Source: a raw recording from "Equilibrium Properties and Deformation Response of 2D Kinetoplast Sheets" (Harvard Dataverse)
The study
The authors film single purified kinetoplasts from the trypanosomatid Crithidia fasciculata in microchannels. A kinetoplast is the mitochondrial genome, a sheet of thousands of interlocked DNA rings. The sample is cell-free: the object is neither a cell nor a vesicle. Ten recordings were made at equilibrium without a field, and one with an electric field driving a kinetoplast into a constriction.

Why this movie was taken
It is one of the ten equilibrium recordings and was not selected for any event. One kinetoplast lies in a PDMS channel 2 µm deep, which holds the sheet face-on; walls are not visible. The loading voltage was off and no stimulus is recorded. Grey is fluorescence of the DNA dye YOYO-1 (63x/1.4 oil objective). There are 600 frames, 0.08 s apart, 0 to 47.92 s, the first 48 s of a 100 s recording. Each averages 4 raw frames (50 frames/s, the depositors' rate), so faster motion is blurred. Scale 0.0432 µm per pixel after 4x enlargement (raw 0.173); field 12.6 x 11.8 µm. Light smoothing, fixed contrast, no registration or bleach correction. Temperature unknown.

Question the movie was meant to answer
With no field, do the kinetoplast's position, orientation, outline and brightness pattern change over time, and if so, how?

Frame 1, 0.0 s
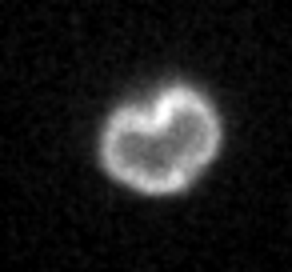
This kinetoplast is the purified mitochondrial genome of *Crithidia fasciculata*. From other work, it holds roughly 5,000 minicircles of about 2.5 kb and a few dozen maxicircles, topologically linked like chain mail. In the living parasite, maxicircles encode mitochondrial proteins and rRNAs, minicircles supply guide RNAs for editing their transcripts, and basic proteins pack the network into a disc about 1 µm wide. Freed from the cell, the network swells into a soft, cup-like sheet. With no motors, metabolism or field here, thermal collisions should be its main driver, resisted by ring linkage, DNA elasticity and drag near the channel walls. The recording asks how far such agitation moves, turns and reshapes it.

The sheet now lies open and roughly face-on, about 5 µm across, far wider than its packaged form. YOYO-1 reports more DNA in projection along a continuous rim than across the dimmer interior, consistent with a dense edge or a border curled out of plane. The rim bends inward at one deep notch, making a heart shape; the brightest DNA lines one flank, probably where the edge folds or stacks. A smaller bright patch lies on the rim roughly opposite, perhaps a local cluster of rings. One frame cannot show whether either is permanent.

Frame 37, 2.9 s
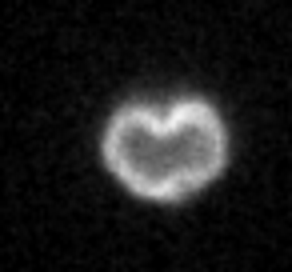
The kinetoplast is jostled thermally but keeps its overall architecture: it turns by very roughly 20° clockwise while its border flexes. The turn is not steady. The sheet lengthens along the lobe beside the bright flank by 0.5 s and wobbles with little net rotation until about 1.9 s, and most of the reorientation follows in the last second. Such back-and-forth motion fits Brownian rotation coupled to bending modes, with no field needed, though one short interval cannot exclude weak residual flow.

The notch survives throughout, yet its angle and depth vary, and it ends as a more symmetrical V. The fold therefore relaxes more slowly than the small undulations of the rim, perhaps because it is built into the network's curvature. The intense flank spreads and dims locally, as expected if overlapping DNA partly unstacks or tilts. The opposite patch blurs and re-forms while shifting along with the turning rim, so it may be a fixed dense region, a recurring crease, or both.

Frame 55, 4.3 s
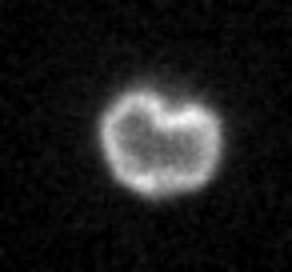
The kinetoplast keeps fluctuating about the same folded shape and turns roughly another 20° clockwise, in two steps. The first 8° or so come by 3.4 s; the sheet then hardly reorients until about 3.8 s, and the other 12° follow in the final half second, taking the net turn to about 40°. In that last step one lobe rises, the lobe by the bright flank drops, and the small rim patch opposite moves in the matching rotational sense, so the turn is partly rigid-body. A free disc this size should have an rms rotation of about 15° over such times (less near walls), so thermal torque is plausible; repeated same-sense turns do not establish a drive.

The sheet also bends: the notch changes from a symmetrical V to a steep side meeting a bright, flatter shelf, probably because the folded border tilts. The flank's DNA signal concentrates briefly at 3.6 s, spreads and brightens again, so its earlier dimming was reversible. The opposite patch smears and then sharpens while keeping its place along the rim, favouring a dense region or persistent crease there over a randomly placed fold.

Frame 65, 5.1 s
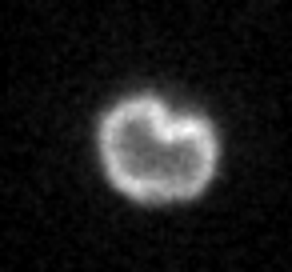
The kinetoplast stays in the same folded state and carries on with the preceding clockwise turn before pausing. It reorients by about 8–10° by 4.8 s, with notch, bright flank and opposite patch moving in the same sense, and then holds or slips back slightly, leaving a net clockwise turn near 50°. Meanwhile the whole sheet drifts about 0.3 µm away from its notched side. A free disc this size could diffuse that far in 0.8 s, even with some slowing by the walls. The uneven pace suits thermal torque better than a constant rotational drive.

Bending at the fold accompanies this. The broad shelf beside the notch gives way to a sharp V at 4.7 s, flattens again at 5.0 s, and ends as a deeper V with dense DNA down to its tip. Reshaping within tenths of a second while the notch itself persists suggests that the border flexes around a slowly relaxing crease. The opposite patch fades and only weakly recovers in place, so its brightness probably depends partly on local tilt or overlap, not just on a fixed cluster of rings.

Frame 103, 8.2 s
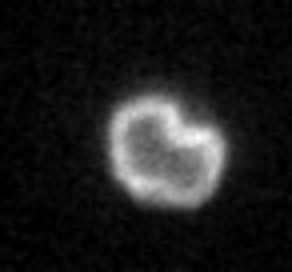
The kinetoplast mostly holds its orientation until about 7.1 s, slipping back only slightly, then turns roughly 15° clockwise by 8.2 s. The notch, bright flank and opposite patch move together, so this is largely a whole-sheet turn, although bending contributes. Net rotation is now near 60°. A free disc this size would have an rms rotation of about 35° in 8 s, less near walls, so this is well above the typical excursion; diffusion remains plausible, but repeated turns in one sense keep a weak residual flow possible.

The border also bends opposite the notch. The rim pushes inward beside the patch at 5.6 s, relaxes by 6.6–7.1 s, then indents again. By 8.2 s the interior is pinched between notch and patch, and the outline is more angular. A shallow crease may link these sites, with the two lobes flexing about it. The patch regains intensity in place, supporting a persistent dense or curled region whose brightness varies with tilt.

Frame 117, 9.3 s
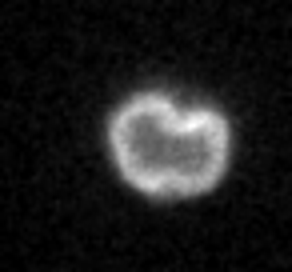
The kinetoplast now turns back: it rotates roughly 15–17° counterclockwise, the first lasting reversal so far, cutting the net clockwise turn to about 45°. The lobe carrying the bright flank rises, and notch, flank and opposite patch all swing by about the same angle, so this is a whole-sheet rotation. Most of it comes before 8.6 s, followed by a pause and a smaller step after 9.0 s. This reversal favours thermal torque and weakens the steady residual flow I left open earlier, though slow flow beneath the fluctuations is not excluded.

The border opposite the notch springs outward, rounding the angular outline by 8.6–8.7 s, so the pinch there was a reversible bend. The flank changes from a flat shelf to a sloping, compact dense streak, probably as its folded edge tilts. Both notch and patch persist, so the underlying fold outlasts these faster modes.

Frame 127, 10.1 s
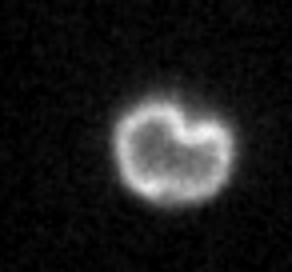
The kinetoplast turns clockwise again, but only by about 5°, recovering roughly a third of the preceding reversal and bringing its net rotation to about 50°. The notch, the lobe with the bright flank and the opposite patch all shift in the same sense, so whole-sheet rotation takes part. The sheet also drifts about 0.3 µm, with a slight backward step near 9.7 s. Such stop-and-go motion remains within what thermal agitation should give, although the lasting clockwise bias still cannot exclude weak flow.

The fold changes shape as it turns. Its sloping streak of dense DNA spreads into a longer, flatter shelf after 9.7 s, and the other side of the notch becomes steep, probably as overlapping border tilts or redistributes. The rim beside the opposite patch dents slightly at 9.5 s and again around 9.9 s, then rounds out. The earlier pinch thus recurs beside the patch, which suggests a soft or weakly creased site where bending is favoured.

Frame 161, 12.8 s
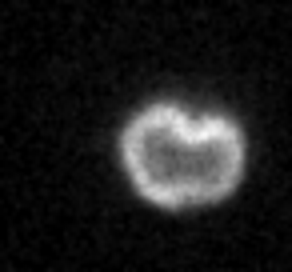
The kinetoplast reverses again, turning roughly 10° counterclockwise and leaving the net clockwise turn near 35–40°. The notch, both lobes and the opposite patch shift in the same sense, so whole-sheet rotation contributes along with bending. Most of the lasting turn comes after 11.4 s, following an earlier back-and-forth wobble. This second reversal further favours thermal torque over a steady rotational drive. The sheet also wanders about 0.4 µm, mainly before 10.6 s and after 11.9 s, with a slight retreat between.

The fold flexes from a shelf to a V by 10.6 s, back to a shelf with intense DNA at 11.4 s, then to a broad, nearly symmetrical V at 12.8 s, with dense DNA now on both sides. The shape returns to a form seen near 2.9 s, suggesting that the border fluctuates around a preferred fold. The rim looks broader at the end, perhaps because more of it tilts or overlaps, although defocus could contribute. The opposite patch spreads by 12.3 s and only partly recovers, again implicating local tilt or overlap.

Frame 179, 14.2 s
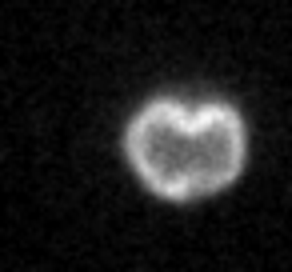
The kinetoplast keeps turning counterclockwise, by roughly 8–10°, leaving a net clockwise turn near 30–35°. After a slight setback around 13.0–13.2 s, the lobe with the bright flank rises and the opposite patch swings along in the matching sense, mainly by 13.5 s and again toward 14.2 s, so whole-sheet rotation dominates. The sheet also drifts about 0.4 µm toward its notched side. With about half the earlier clockwise turn now undone, constant rotational drive is less likely and thermal torque is favoured.

The notch passes from an uneven, shelf-like form at 13.0–13.3 s to a nearly symmetrical V, another return toward the preferred fold. The patch re-forms as a compact bright spot that reaches slightly inward by 14.2 s, as expected if a persistent dense or creased border tilts or overlaps again. The rim narrows somewhat from its 12.8 s breadth, so that broadening was reversible, whether from tilt or focus.

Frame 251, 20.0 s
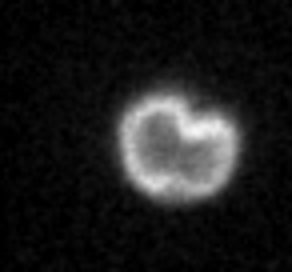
The kinetoplast reverses its recent turn, rotating roughly 20° clockwise and returning to a net clockwise turn near 50°. The lobe carrying the bright flank drops and the opposite patch swings along in the matching sense, so whole-sheet rotation dominates, although wobbles around 16 and 18 s interrupt it. A free disc this size should diffuse about 30° in 6 s, less near walls, so thermal torque suffices. The sheet first wanders about 0.25 µm toward the flank's lobe, reaching some 1.2 µm from where it began by about 17.7 s, then moves back about 0.4 µm in the last second.

The fold alternates between a V and a steep side with a bright shelf, ending as the shelf with its DNA concentrated at the notch corner. This resembles earlier states, which suggests the border explores a small set of shapes around one persistent crease. Beside the patch, the dense rim reaches inward at 16–17 s and again at 20.0 s while the outer outline stays rounded. The notch and this site again narrow the interior between the lobes, supporting a shallow crease linking them, probably bent partly out of plane.

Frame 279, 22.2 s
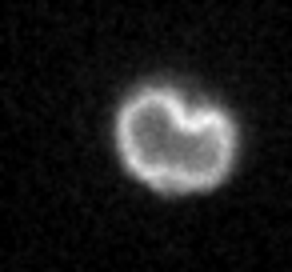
The kinetoplast wobbles with almost no net rotation: it turns just under 10° clockwise by about 21.4 s, mostly after 20.4 s, then undoes this by about 22 s, staying near a net 50°. The notch, the lobe beside the bright flank and the opposite patch shift in matching senses, so much of the wobble is whole-sheet motion. The sheet first drifts about 0.2 µm away from its notched side by 20.4 s, then moves back nearly 0.5 µm, ending about 0.3 µm past its starting place toward that side. These reversals fit thermal agitation better than steady flow.

The fold opens from its steep side and dense shelf into a V with DNA bright along both arms, again returning toward a recurring shape. Opposite it, the compact patch spreads after 21.5 s into a bright line set inward, with dimmer DNA projecting beyond it. The dense rim therefore need not mark the outermost edge; probably the border curls inward while the cup-like sheet bulges past it, supporting out-of-plane bending. The narrower rim may reflect this tilt or better focus.

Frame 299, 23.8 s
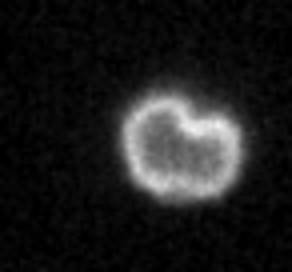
The kinetoplast mainly drifts and flexes, with little net rotation: it moves about 0.35 µm, mostly after 23.0 s, away from its notched side and toward the lobe with the bright flank. A free disc this size could diffuse that far in 1.6 s, less easily near walls, so thermal agitation remains sufficient. Because the drift retraces part of the previous move toward the notched side, it gives little support to steady flow.

The fold flexes faster than the sheet travels. Its V broadens to a flatter floor by 22.8 s, becomes a dense shelf at 23.0–23.3 s, sharpens to a V at 23.6 s and flattens again by 23.8 s. Revisiting both forms in under two seconds again suggests soft bending about one lasting crease. Opposite it, the inward line of dense DNA gathers into a compact patch by 22.8 s, which stays in place until 23.6 s and then spreads. Its return to the same rim site supports a persistent structure whose overlap or tilt varies.

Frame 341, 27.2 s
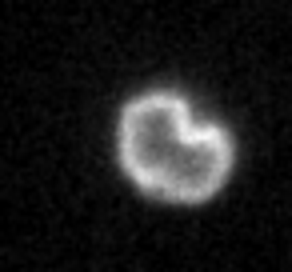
The kinetoplast resumes its clockwise wandering, turning roughly 10–15° to a net clockwise turn near 60–65°. It first tips slightly the other way by 24.4 s, turns clockwise by 25.5 s, pauses around 26.1 s, then turns further by 26.6 s and wobbles. The lobe with the bright flank drops as the opposite patch swings along, so whole-sheet rotation dominates. A drift of only about 0.3 µm and an rms rotation of roughly 20° expected for a free disc over this time keep thermal agitation sufficient; the clockwise bias remains unexplained but unproven.

The fold opens into a shallow saddle at 24.4 s, then deepens unevenly into a steep side meeting a dense shelf at nearly a right angle. Opposite it, the dense rim reaches inward at 25.5 s, fades and rounds out at 26.1 s, and returns by 26.6 s. Because the flank stays intense while the patch fades, the two sites can bend partly independently; the shallow crease suggested between them is at most a loose coupling.

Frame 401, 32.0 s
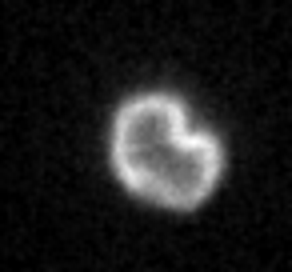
The kinetoplast again wobbles back before turning further clockwise. It rotates about 10° counterclockwise by 28.0 s, then swings back by roughly 20° by 30.4 s, and from there fluctuates around a net clockwise turn of 70–75°, the largest so far. The flank and opposite patch shift in matching senses, so the whole sheet takes part. The sheet drifts a few tenths of a micrometre in changing directions, ending about 0.4 µm away from its notched side. These reversals still suit thermal agitation; weak flow beneath them remains possible.

The border also reshapes: the sheet lengthens by a few per cent across its two lobes from 30.4 s, and the lobe beside the flank becomes pointed by 32.0 s. Probably that lobe's edge is bending, since the border here remains soft while the notch persists. The flank's DNA spreads along a thick shelf at 28.8 s, then gathers into a compact streak by 32.0 s, consistent with shifting tilt or overlap. Opposite it, the compact patch smears inward from 30.4 s, weakens and partly returns, so this recurring site still varies with local bending.

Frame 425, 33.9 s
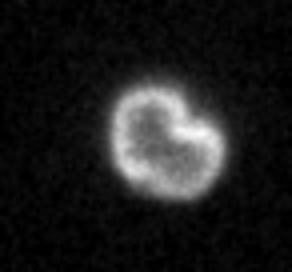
The kinetoplast mainly drifts and relaxes a bend, with almost no net turn. It moves about 0.4 µm, mostly by 33.3 s, toward its notched side and the lobe across the notch from the bright flank, within free-disc diffusion over 1.9 s. The flank and opposite patch shift together, so this is whole-sheet motion, and net rotation stays near 70–75°. The clockwise wandering has paused again, as is usual for thermal torque.

The pointed end of the lobe beside the flank rounds out by about 33.0 s, so that point was a reversible bend of a soft edge. At the notch, the steep corner opens into a wider V, and by 33.9 s the flank's DNA lies in a flat streak with dimmer DNA projecting beyond it. Probably the border there curls inward while the sheet bulges past it, as inferred earlier opposite the notch. The patch weakens at 33.0–33.3 s, then re-forms in place beside a small outer dent by 33.9 s, again favouring a persistent soft crease there.

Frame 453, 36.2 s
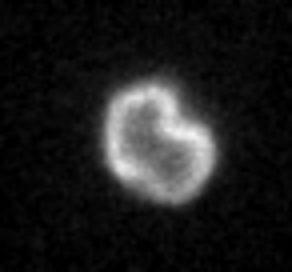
The kinetoplast rocks back and then forward, with little net rotation. It turns about 8–10° counterclockwise by 35.4 s, then roughly 10° clockwise by 36.2 s, ending near a net 75°. The bright flank tilts and the opposite patch shifts in matching senses, so part of this is whole-sheet motion. It also drifts about 0.3 µm, mostly after 35.1 s and partly away from its notched side. Free-disc diffusion still covers both; the clockwise bias stays unresolved.

As it turns clockwise, the sheet briefly lengthens by about 4% across its lobes and narrows slightly between notch and patch. A soft network can do this by bending about the fold or deforming in plane, which one projection cannot separate. Before that, the rim beside the patch pushes inward at 34.6–35.0 s, partly relaxes, and does so again at 35.8 s, then straightens. The flank's dense shelf spreads into a sloping band along a more open notch. The crease persists while DNA overlap along it probably shifts.

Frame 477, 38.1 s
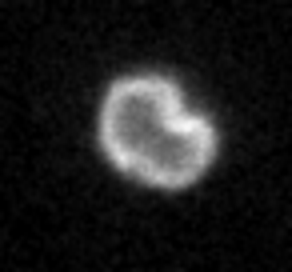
The kinetoplast turns clockwise to its farthest orientation yet, a net turn just above 80° near 37.0 s, then swings back about 8° within half a second and stays near 74°. Notch, bright flank and opposite patch move together both ways by about 7–10°, so the whole sheet rocks rather than only its fold. After 37.8 s it drifts roughly 0.3 µm toward the lobe across the notch from the flank, with little further turning. Both steps are within free-disc diffusion, and the quick reversal again suits thermal torque.

The fold cycles again: its DNA gathers into a compact streak by 37.1 s, lies flat at 37.4 s, sharpens into a V at 37.8 s and broadens by 38.1 s. The rim beside the patch kinks inward at 36.5 s, relaxes, and ends with a small outer dent, supporting the soft site proposed there. The patch smears at 37.1 s and re-forms in place by 37.4 s, again pointing to changing tilt or overlap. The broader, softer rim at the end could reflect tilt or slight defocus.

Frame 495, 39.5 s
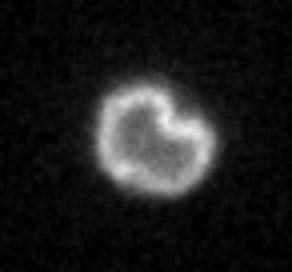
The kinetoplast turns back by nearly 10° counterclockwise, leaving a net clockwise turn near 65°. It first wobbles about 5° the other way; the return of some 14° follows 38.8 s. The flank and opposite patch end shifted in the same rotational sense, so the whole sheet takes part. It also drifts about 0.4 µm roughly away from its notched side, mainly after 38.8 s. Both movements are small enough for thermal agitation, and the reversal again argues against a constant rotational drive.

The fold keeps its DNA in a compact, intense streak until 39.3 s, then deepens within about 0.2 s as the signal spreads around the notch tip and along the shelf. Probably the overlapping border partly unstacks or tilts. Opposite, the rim reaches inward beside the patch at 38.3–38.8 s and relaxes by 39.0 s. Because the notch deepens only after this bend has relaxed, the two sites again seem loosely coupled.

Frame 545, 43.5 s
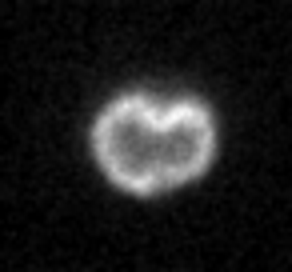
The kinetoplast makes its largest and fastest counterclockwise turn so far, about 30° in all, cutting the net clockwise turn to about 30–35°. It slips back some 8° by 40.3 s, tips further by 42.2 s and partly returns; then, from about 42.9 s, it swings more than 20° in roughly 0.6 s as the lobe with the bright flank rises and the other drops. Notch, flank and opposite patch all move by 20–23°, so this is a whole-sheet rotation. A free disc's rms rotation is about 25° in 4 s but only about 10° in 0.6 s, less near walls, so the last swing is a rare step for thermal torque; chance can supply one in a long record, yet a brief flow or a contribution from bending cannot be excluded. Undoing half of the accumulated turn does weaken steady rotational drive. The sheet wanders about 0.3 µm and nearly returns.

The fold flexes from shelf to V at 42.2 s, back to a shelf, then to a broad V with dense DNA along both arms, again revisiting its recurring shapes. The rim beside the patch bends inward at 41.5 s, rounds out at 42.2 s and bends inward again at 42.9 s, supporting a persistent soft site.

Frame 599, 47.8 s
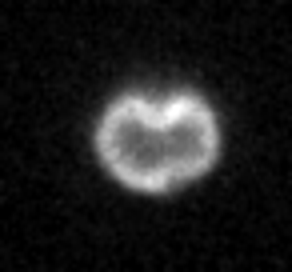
The kinetoplast ends the recording still wandering about one folded shape. It rocks roughly 10° clockwise by 46.4 s, then turns about 16° counterclockwise by 47.3 s, ending at a net clockwise turn near 25°. Notch, bright flank and opposite patch shift in matching senses in both phases, so whole-sheet rotation takes part throughout, with bending superimposed. A drift of about 0.3 µm toward the flank's lobe follows after 47.3 s. A free disc's rms rotation over 48 s would be about 85°, less near walls, so the earlier clockwise bias needs no steady drive.

The fold passes from V to shelf and back to a nearly symmetrical V, its DNA now concentrated on the flank arm. The patch reaches inward at 45.0–46.4 s, then settles beside a small outer dent. Bending therefore reshapes the border within a second, whereas the notch and dense rim outlast the recording, probably reflecting curvature or creases held by the linked network.

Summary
The kinetoplast behaves as a soft, linked DNA sheet: thermal collisions move and bend it, while ring linkage and DNA elasticity probably preserve its form. It stayed open, about 5 µm wide and heart-shaped throughout, with one deep notch, a DNA-dense flank and a smaller patch roughly opposite. The whole sheet turned clockwise by about 60° by 8.2 s, fell back to about 45° at 9.3 s and 30–35° at 14.2 s, reached 70–75° from 30 s and just above 80° near 37 s, then returned to about 25° by 47.8 s, partly in one fast swing of more than 20° just before 43.5 s. It wandered up to about 1.2 µm from its start and ended within a few tenths of a micrometre of it. Over half a second it moved roughly tenfold less in mean-square terms than a free disc would, as expected if the channel walls add drag. Bending was faster: the notch switched between V and shelf within tenths of a second (4.3–5.1 s, 22.2–23.8 s), one lobe became pointed around 31–32 s and rounded by about 33 s, and the rim beside the patch repeatedly bent inward. These reversals fit Brownian motion about a preferred folded shape. One sister recording shows what transport looks like, a kinetoplast carried steadily some 16 µm in 48 s; nothing similar occurs here, but a weak, unsteady flow is not excluded.

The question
Yes: position, orientation, outline and brightness pattern all fluctuate without a field, but around a persistent architecture. The movie answers this clearly in description and only partly in mechanism. The sheet is turned clockwise at 9.3 and 33.9 s relative to 0.0 s, displaced at 22.2 s, and near its starting position but still turned at 47.8 s. Its notch is a sloping fold at 0.0 s, a V at 22.2 s and a steep side with a flat shelf at 33.9 s. The patch is compact at 0.0 s, a line at 22.2 s and compact again at 33.9 s, while total DNA signal stays constant within about 1%, so the pattern changes by redistribution in projection. One projection cannot separate tilt, overlap and in-plane deformation, and one sheet cannot establish equilibrium statistics.

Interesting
1. The notch and patch stay roughly opposite throughout (confident). They could mark a shallow crease. A replicating network becoming two-lobed is a weaker guess: division follows doubling of the network [PMC10719067], yet this sheet is no larger than three sister kinetoplasts, of which at least two also carry a notch. Replication at antipodal sites is weaker still, since in *Crithidia* new minicircles are reattached around the whole circumference [PMC10719067]. Comparing total YOYO-1 signal among kinetoplasts, and testing minicircle nicking in networks sorted by replication stage, would help.

2. The flank is almost always the densest DNA, although its shape varies (confident). It may be a fold, or extra rings or linkage (uncertain). Volumetric imaging could separate folding from composition, and maxicircle-specific probes could test for local enrichment. Controlled decatenation or edge cutting could test whether linkage holds the notch.

3. The flank remains on the same side of the notch, so no face flip or rim circulation is seen (fairly confident). The shallow channel may prevent flipping, while the linked network carries its rim as a fixed material border. Longer recordings in deeper channels, with sparse labels on individual rings, could test both.

